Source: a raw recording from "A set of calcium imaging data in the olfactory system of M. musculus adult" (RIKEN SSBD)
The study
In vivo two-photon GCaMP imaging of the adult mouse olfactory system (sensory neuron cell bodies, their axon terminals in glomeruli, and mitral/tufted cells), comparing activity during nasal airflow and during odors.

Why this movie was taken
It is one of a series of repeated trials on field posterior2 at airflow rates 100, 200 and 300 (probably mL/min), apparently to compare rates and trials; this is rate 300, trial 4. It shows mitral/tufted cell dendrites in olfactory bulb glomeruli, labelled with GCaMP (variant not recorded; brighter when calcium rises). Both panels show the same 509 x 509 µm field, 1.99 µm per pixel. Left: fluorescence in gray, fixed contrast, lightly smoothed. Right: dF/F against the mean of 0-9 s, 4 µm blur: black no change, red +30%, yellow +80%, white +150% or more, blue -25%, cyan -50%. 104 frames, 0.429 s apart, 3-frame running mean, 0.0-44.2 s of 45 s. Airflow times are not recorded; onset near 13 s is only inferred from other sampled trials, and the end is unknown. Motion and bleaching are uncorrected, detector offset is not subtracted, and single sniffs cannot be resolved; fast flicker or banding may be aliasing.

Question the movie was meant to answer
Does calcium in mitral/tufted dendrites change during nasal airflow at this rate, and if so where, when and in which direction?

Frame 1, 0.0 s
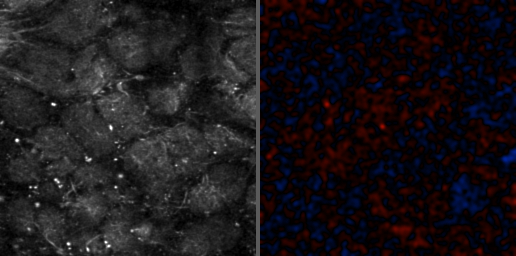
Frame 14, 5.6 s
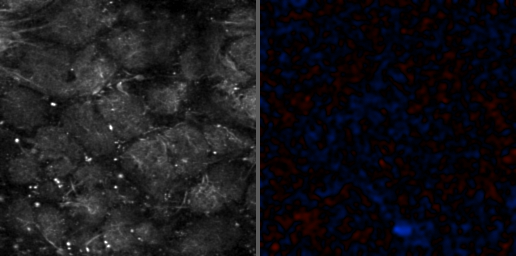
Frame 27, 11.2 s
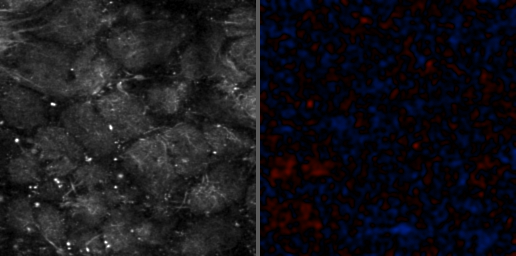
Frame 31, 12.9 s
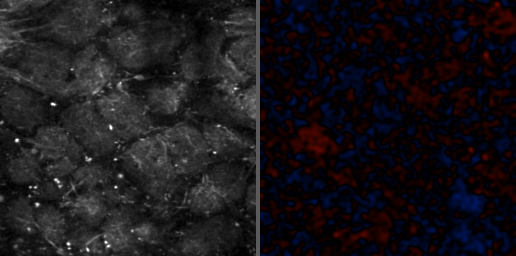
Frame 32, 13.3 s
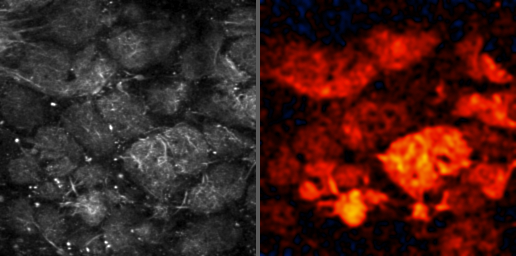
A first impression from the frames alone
Spontaneous swings are concentrated in glomeruli that airflow drives weakly, negatively or biphasically. Frames: before 13 s and after about 32 s, the visible bouts occur in the small lower-edge, rounded left, upper-right and right-edge glomeruli and a small one above the central glomerulus. The central, upper and upper-left glomeruli, among the strongest responders, stay near baseline outside the response. The notes do not tie these two properties together. Inference: ongoing activity may come from tonic sensory drive or intrinsic bursting in a class of glomeruli, while airflow-sensitive ones have low resting activity. Tonically active glomeruli would also have more calcium to lose, which could explain why suppression appears there.

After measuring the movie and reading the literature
Glomeruli strongly driven by airflow rest quietly
In one patch of mouse olfactory bulb, all 12 glomeruli that responded most to airflow through the nose were fairly still beforehand, while 11 of the other 17 fluctuated more than any of those 12.

First, the limits. Everything is from one field. No second animal, input block or breathing trace exists here; motion was not regressed out; I drew the ROIs by hand and chose the response groups after seeing the values. The source paper could not be read.

Within that field, resting calcium fluctuation in mitral/tufted dendrites is lower where airflow drives glomeruli most. All 12 strong responders had resting SD of 1.1-3.0%. Of the other 17, 11 exceeded all of those and 6 did not. Rank correlations are -0.46, -0.49 and -0.60 at rates 300, 200 and 100; the sign holds in 6 of 6 movies, significantly in 4.

This is not the graded law the first reader proposed. Inside each group there is no relation, and intermediate responders, not the weakest, have the highest median. Tiles drawn without ROIs agree in sign and beat spatial surrogates, but the difference is small and not monotonic.

Two other parts of the claim weaken. Late 'bouts' are partly rebound after airflow: BL48_228, Redge and Left repeat across trials with r=0.93, 0.88 and 0.73, against a mean of 0.06 before airflow. Suppression is not significantly tied to resting activity (p=0.065; 0.16 without one glomerulus). Fluctuations shrink during airflow in 4 of 6 glomeruli tested, most clearly B145_230, but not in L170 or RtMid. That fits silencing of ongoing activity in those four, and no more.

Could processing have produced it? The running mean and slow scan hide fast events and allow aliasing. Averaging over large glomeruli lowers SD: with equal patches the 300 result is p=0.052, though 100 and 200 survive. The 8-bit display and unknown offset cannot be checked without raw data. A calcium floor in strong responders could hide small fluctuations. Jitter is minute, yet correlates modestly with many traces (median |r| 0.30-0.34). None clearly explains the result; together they leave substantial doubt.

I put 55% on a biological difference: strongly airflow-driven output channels rest quietly. Its cause (receptor firing, tufted bursting, centrifugal input) is untested.

The nearest paper opened, PMC3027679, found 75% of air-sensitive rat mitral units null with flow off. PMC13116878 describes stable glomerulus-specific basal activity in awake mice. What is left as new is the side-by-side comparison across glomeruli in one field: modest, and a new case of a known kind. Other fields and naris occlusion would decide it.

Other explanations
1. Indicator nonlinearity or a calcium floor makes strong responders look quiet. For: GCaMP is supralinear (established knowledge); detector offset unknown. Against: ROI brightness does not predict SD, though brightness mixes expression and calcium. About 20%, not excluded.
2. Size and spatial averaging. For: area vs SD -0.62; still -0.48 with equal patches; the 300 result falls to p=0.052. Against: 100 and 200 survive (p=0.008, 0.037). About 12% as sole cause; a contributor.
3. Region or depth. For: vertical position lowers rho to -0.34/-0.49. Against: tile surrogates. About 10%; one field cannot settle it.
4. Motion, bleaching, shot noise: about 3%. Jitter is tiny, but motion was not regressed out.
5. Aliased breathing: slow (0.08-0.16 Hz in the active ROIs, 0.24 in Central) and weakly shared, which argues against it; no breathing trace, so open.
6. Rebound mistaken for spontaneous bouts: true for much of the late window, not for the pre-airflow window.

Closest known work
NEAREST OPENED: PMC3027679, rat mitral units with nasal flow off and on. Same: 12 of 45 cells air-sensitive, 75% of those null with flow off, so airflow-driven output cells are mostly quiet without flow. Differs: single units, no glomerular map; resting rates of the 33 air-insensitive cells are not given in the passages read.

PMC13116878 (opened), awake mouse. Same: stable glomerulus-specific basal activity, ongoing fluctuations in high-basal glomeruli, basal activity said to permit decreases. Differs: several cell types; no per-glomerulus comparison of basal fluctuation with airflow response in the passages read.

PMC6597857 (opened): M/T suppression by clean-air inhalation; detection depends on baseline. Cells, no resting variance.

PMC11908152 (opened): M/T glomerular suppression by odor, model only for spontaneously active input.

PMC6596515 and PMC6474342: unavailable, unread.

LEFT AS NEW: only the side-by-side comparison in M/T glomeruli of one field, 12 of 12 quiet against 6 of 17.

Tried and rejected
Graded relation inside response groups: not found. Resting activity as a general predictor of suppression: not significant. Silencing as a general rule: 4 of 6 tested, not L170 or RtMid. Late activity as purely spontaneous: rejected. Single most active ROI as the cause of the response relation: rejected. Duplicated frames and large drift: rejected. Two analysis scripts failed part-way and were rerun. Not run: motion regression, breathing correction, size-matched spatial surrogates, another field or animal (none offered), input block.

